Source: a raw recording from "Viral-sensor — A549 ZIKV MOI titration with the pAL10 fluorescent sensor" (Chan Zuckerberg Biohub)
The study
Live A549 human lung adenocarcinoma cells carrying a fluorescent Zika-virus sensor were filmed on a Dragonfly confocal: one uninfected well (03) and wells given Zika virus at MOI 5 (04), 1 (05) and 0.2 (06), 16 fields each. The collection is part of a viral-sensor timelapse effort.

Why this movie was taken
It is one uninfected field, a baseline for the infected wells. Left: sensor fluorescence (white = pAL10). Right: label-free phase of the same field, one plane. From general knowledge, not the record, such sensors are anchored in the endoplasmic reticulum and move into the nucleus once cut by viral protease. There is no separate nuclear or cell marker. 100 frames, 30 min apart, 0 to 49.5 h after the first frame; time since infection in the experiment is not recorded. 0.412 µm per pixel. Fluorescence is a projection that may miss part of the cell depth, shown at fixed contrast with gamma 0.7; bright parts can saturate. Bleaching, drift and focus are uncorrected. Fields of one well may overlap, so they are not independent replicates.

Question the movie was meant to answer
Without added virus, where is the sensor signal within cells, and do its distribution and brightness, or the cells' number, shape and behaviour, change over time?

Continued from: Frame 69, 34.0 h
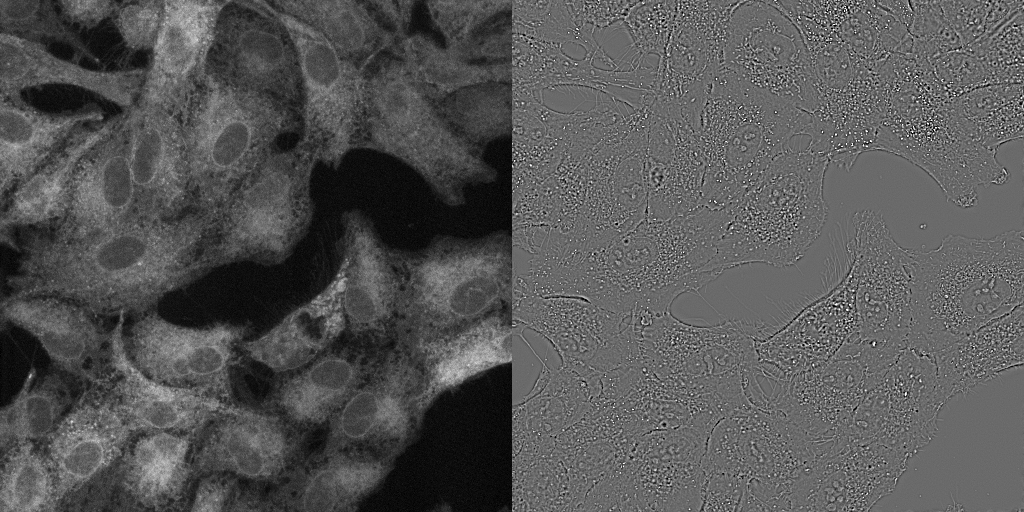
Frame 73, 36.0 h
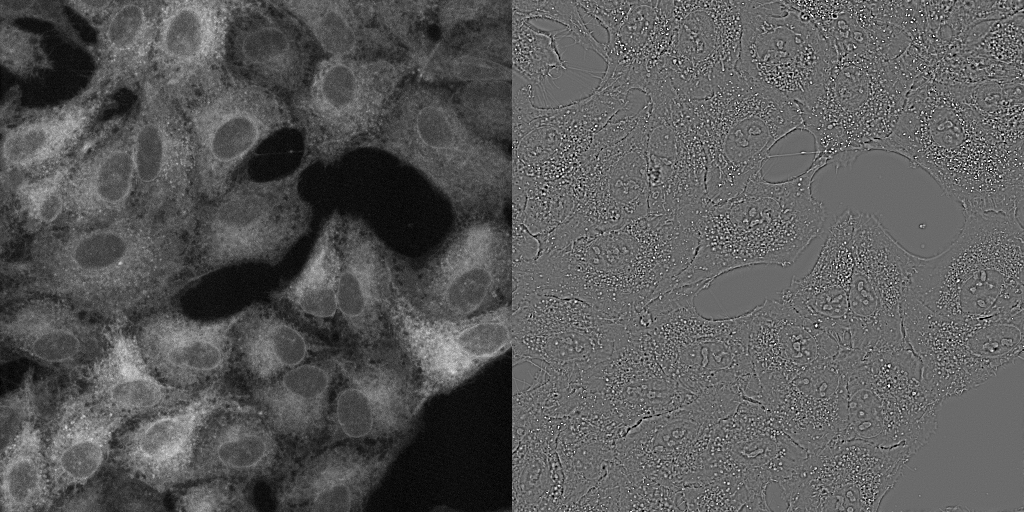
The mitotic cell completes division, and both daughters rapidly rebuild a nucleus that excludes the sensor. Its two halves have separated by 34.5 h and each has a dim, rimmed nucleus by 35.0 h, confirming mitosis and again limiting envelope loss and recovery to about 1.5 h. The upper daughter respreads along its neighbour until their nuclei abut, sharing the tip it had vacated; the lower settles among the group below. The bright daughter left unscored at 34.0 h now also has a dim, rimmed nucleus.

Across the open space, the pointed cell broadens and meets the cell opposite by about 35.0 h, enclosing the gap behind a smooth, concave margin, probably shaped by actomyosin tension. Nearby, a smaller hole widens and stays crossed by a thin fibre. Near the upper margin a stretched cell withdraws toward the field edge at 35.5 h, leaving fibres, a tether and a refractile contracted edge; by 36.0 h granular cytoplasm is respreading there. Mitosis would explain this, but most of the cell is out of view. The sheet therefore closes and tears at once.

The nucleus of the cell bordering the open space carries fine internal lines, probably envelope folds rather than released sensor.

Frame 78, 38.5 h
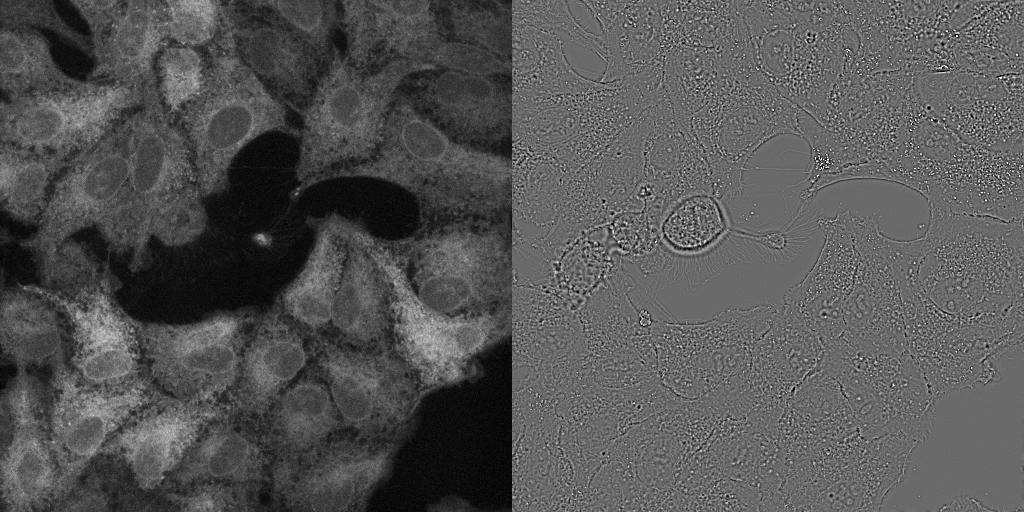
Mitosis and cell contraction tear this uninfected sheet open. The cell left of the central gaps keeps a dim nucleus through 37.5 h, then loses its rim around an irregular dark zone at 38.0 h, consistent with condensed chromosomes excluding ER. Two thick, granular bodies there at 38.5 h are probably its daughters, though their nuclei are unresolved.

Its neighbour spanning the holes is stretched thin as they widen, and its nucleus, visible at 37.5 h, is no longer resolved at 38.0 h. By 38.5 h it is a refractile ball, leaving a fan of retraction fibres and a tether to a small sensor-bright knob. The separate gaps merge where it lay. Mitotic rounding fits this order best, although elastic recoil may help and death cannot yet be excluded. The ball's weak sensor signal may mean it has risen beyond the imaged depth, not lost sensor.

Near the upper margin, the very bright dense-patch cell contracts around dark zones at 37.0 h and is two bodies by 37.5 h; the upper now shows a dim nucleus. Born at about 8.5 h, it has cycled in about 28.5 h, so the patch did not prevent division. Scorable interphase nuclei elsewhere still exclude the sensor.

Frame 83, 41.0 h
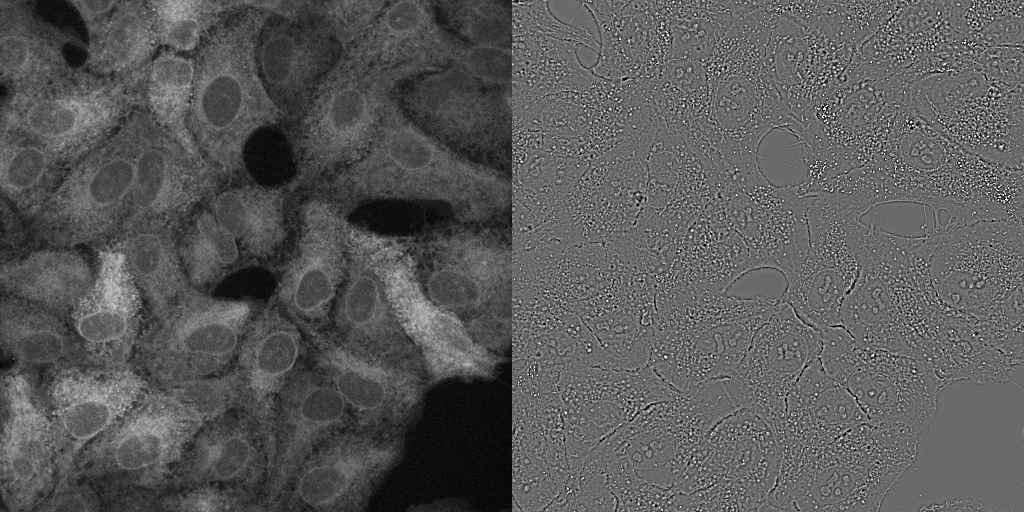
These uninfected cells repair the tear from both sides of mitosis, and the sensor is again kept out of the new nuclei. The refractile ball is gone by 39.0 h, replaced by granular cytoplasm pushing small lobes onto the bare substrate. Two dim nuclei are visible there by 40.0 h and are rimmed and nearly touching by 41.0 h, one deeply notched. Mitotic rounding followed by division now fits best, arguing against death and showing that the ball's weak signal was not lasting sensor loss.

The respreading daughters bridge the large gap by 39.5 h, dividing it into holes that shrink with smooth, rounded margins, probably through protrusion combined with actomyosin tension.

The two granular bodies beside them also spread, supporting division: one has a clear dim nucleus by 40.5 h, while the other's boundary remains obscured. The upper pair now has two rimmed nuclei. The bright cell below withdraws its side process by 39.0 h, but its dense, punctate sensor remains cytoplasmic.

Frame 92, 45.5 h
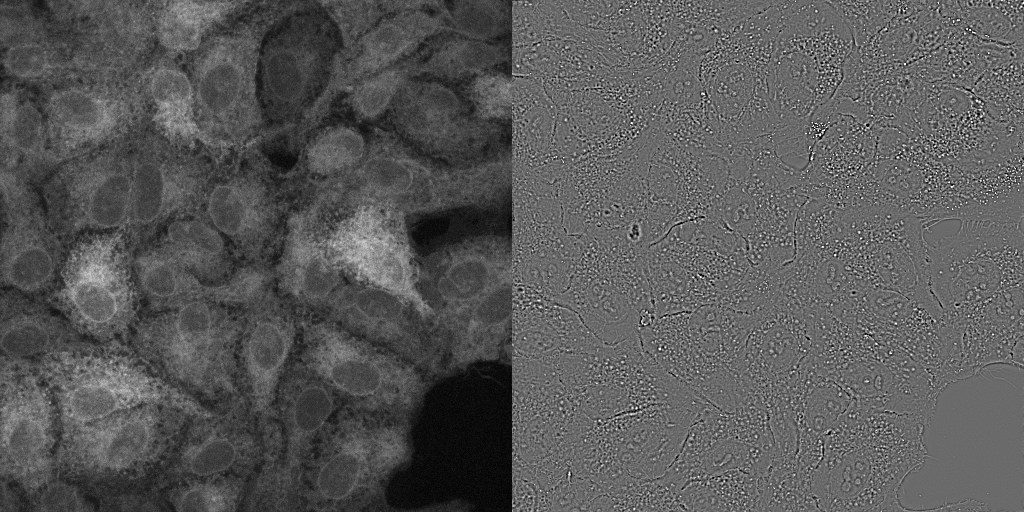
These uninfected cells reseal most of the tear while continuing to move and divide. The hole below the notched daughters closes by about 43.0 h and the rounder one above shrinks to a sliver, whereas the slit nearer the open substrate narrows and then reopens. The notched daughters' nuclei move clearly apart, further supporting completed division.

The bright cell at the open edge withdraws its lower end by 43.0 h, then pulls inward with its nucleus at the trailing end and its sensor-rich front spread against or over neighbours. This is probably ordinary migration with rear retraction. Its nucleus stays rimmed and dimmer than the front through 44.0 h; by 45.5 h bright cytoplasm partly overlaps it, so scoring is less secure.

An upper cell still has a dim nucleus at 44.0 h, but at 44.5 h it is rounded with sensor around a sharp dark zone, consistent with chromosomes excluding ER, and at 45.0 h two compact daughters flank a new gap. The gap has filled by 45.5 h, but the lower daughter looks evenly filled with sensor. Earlier daughters looked like this briefly, so it is not evidence of cleavage.

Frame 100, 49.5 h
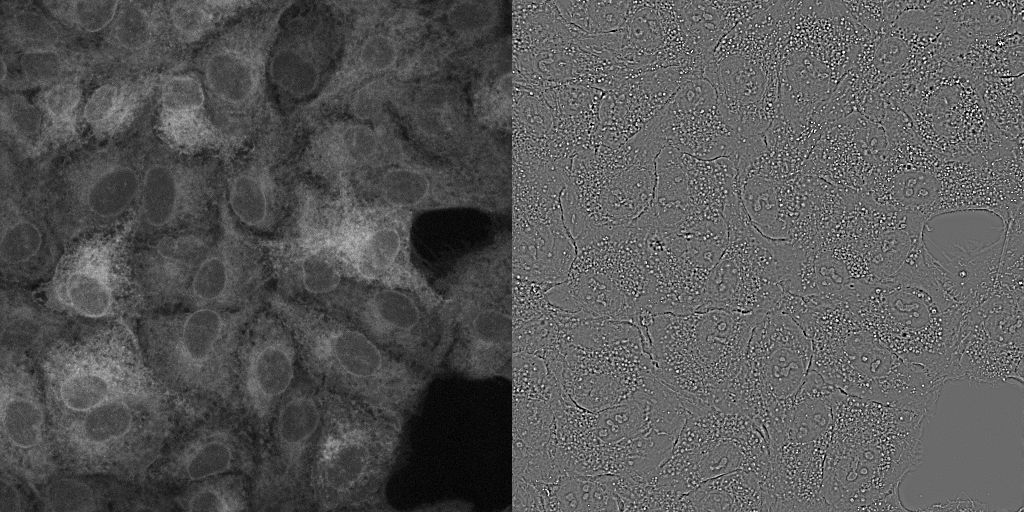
These uninfected cells are still dividing as the movie ends, and the sensor returns to its cytoplasmic ER pattern each time. An upper-left cell with a dim nucleus at 46.0 h is a refractile ball around an irregular dark zone by 47.0 h, consistent with chromosomes excluding ER. It is two compact bodies at 47.5 h, and by 49.5 h both are respreading with rimmed nuclei. The evenly filled daughter from 45.5 h flattens and now shows a dim nucleus, confirming that its filling was transient.

The gap beside that daughter stays closed, while the slit near the open substrate rounds into a smooth hole, probably under tension. The bright cell there is scorable again, with a rimmed nucleus. Below, a cell bordering the open space has just gathered coarse sensor patches around a mottled nucleus, perhaps entering mitosis.

Roughly 17 cells have become about 40, through division and probably some immigration, and they now cover about 92% of the field instead of 47%. No sustained nuclear filling appeared, though infected wells must be scored outside mitosis.

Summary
These uninfected A549 cells keep the sensor in an ER-like pattern while they move, divide and fill the field. At 0.0 h roughly 17 cells carry it as a cytoplasmic mesh with bright nuclear rims, consistent with ER continuous with the nuclear envelope; by 49.5 h about 40 cells do, through division and probably some immigration, and cell cover has risen from about 47% to 92%. In mitosis the cell rounds, the rim disappears and the sensor surrounds a dark zone, consistent with condensed chromosomes excluding ER (0.5, 6.5, 22.5, 34.0, 44.5 h). Daughters usually regain dim, rimmed nuclei within about 1.5 h of the rim's loss, although some stay unscorable longer.

Rounding and migration also strain the sheet. Cells withdraw onto retraction fibres, gaps open, and neighbours or respreading daughters advance into them. The largest tear formed around 38.5 h as two neighbours entered mitosis; it had mostly resealed by 45.5 h. Smooth gap margins suggest actomyosin tension, though actin was not imaged. No cell clearly died.

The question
The movie answers the localisation question clearly for this field. Without added virus, the sensor is cytoplasmic and perinuclear, and scorable interphase nuclei are mostly dimmer than the surrounding cytoplasm, with a typical nuclear-to-cytoplasmic ratio near 0.87 both at 0.0 and at 49.5 h. In one MOI 5 field of the same experiment, by contrast, the filled nuclei reach at least eight times their cytoplasm by 25 h. Uninfected nuclei are not empty, so low-level cleavage or free fluorophore cannot be excluded. Daughters may look evenly filled briefly (23.0, 45.5 h), a possible false positive.

Cell number rises, and cells become more crowded and somewhat more compact. Mean brightness over cells fluctuates and ends roughly 15% lower, with no clear rise in cell-to-cell differences; another uninfected field also dims. Expression, thickness, focus and bleaching cannot be separated. One field cannot give a false-positive rate.

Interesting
1. Refractile granules go from crowding in a few cells at 0.0 h to most of the sheet by 36.0 and 49.5 h. Granule contrast becomes more even between regions rather than higher overall, and an uninfected and an infected field show the same evening out, so it needs no infection. They could be lipid droplets, lysosomes or lamellar bodies, redistributed by division, crowding or medium depletion. Confidence is moderate, because focus affects their contrast. Test with lipid and lysosome dyes at several densities, with and without fresh medium.

2. Dense sensor patches persist beside some nuclei. In one bright cell born at 8.5 h the nucleus beside the patch is notched and smooth by turns, and the cell still divides at 37.0 h; a daughter born at 26.5 h keeps a lobed nucleus through 34.0 h. Juxtanuclear ER, or Golgi or centrosome crowding, may press on the nucleus, or overexpressed sensor may reorganise the ER. The patch is clear; its cause is not. Test with ER, Golgi and centrosome markers and a range of expression levels.

3. Neighbours sometimes enter mitosis almost together (22.5, 31.5 h). The 22.5 h pair can be followed back to the small two-nucleus island at 0.0 h, where they already lay side by side, so they are probably sisters that kept their cycles matched for at least 22 h. The 31.5 h pair was not traced and may be sisters, cells responding to shared conditions, or coincidence. Confidence is moderate for the first pair and low for the second. Test by lineage tracking with a nuclear marker, comparing sister and non-sister timing against randomised pairs.

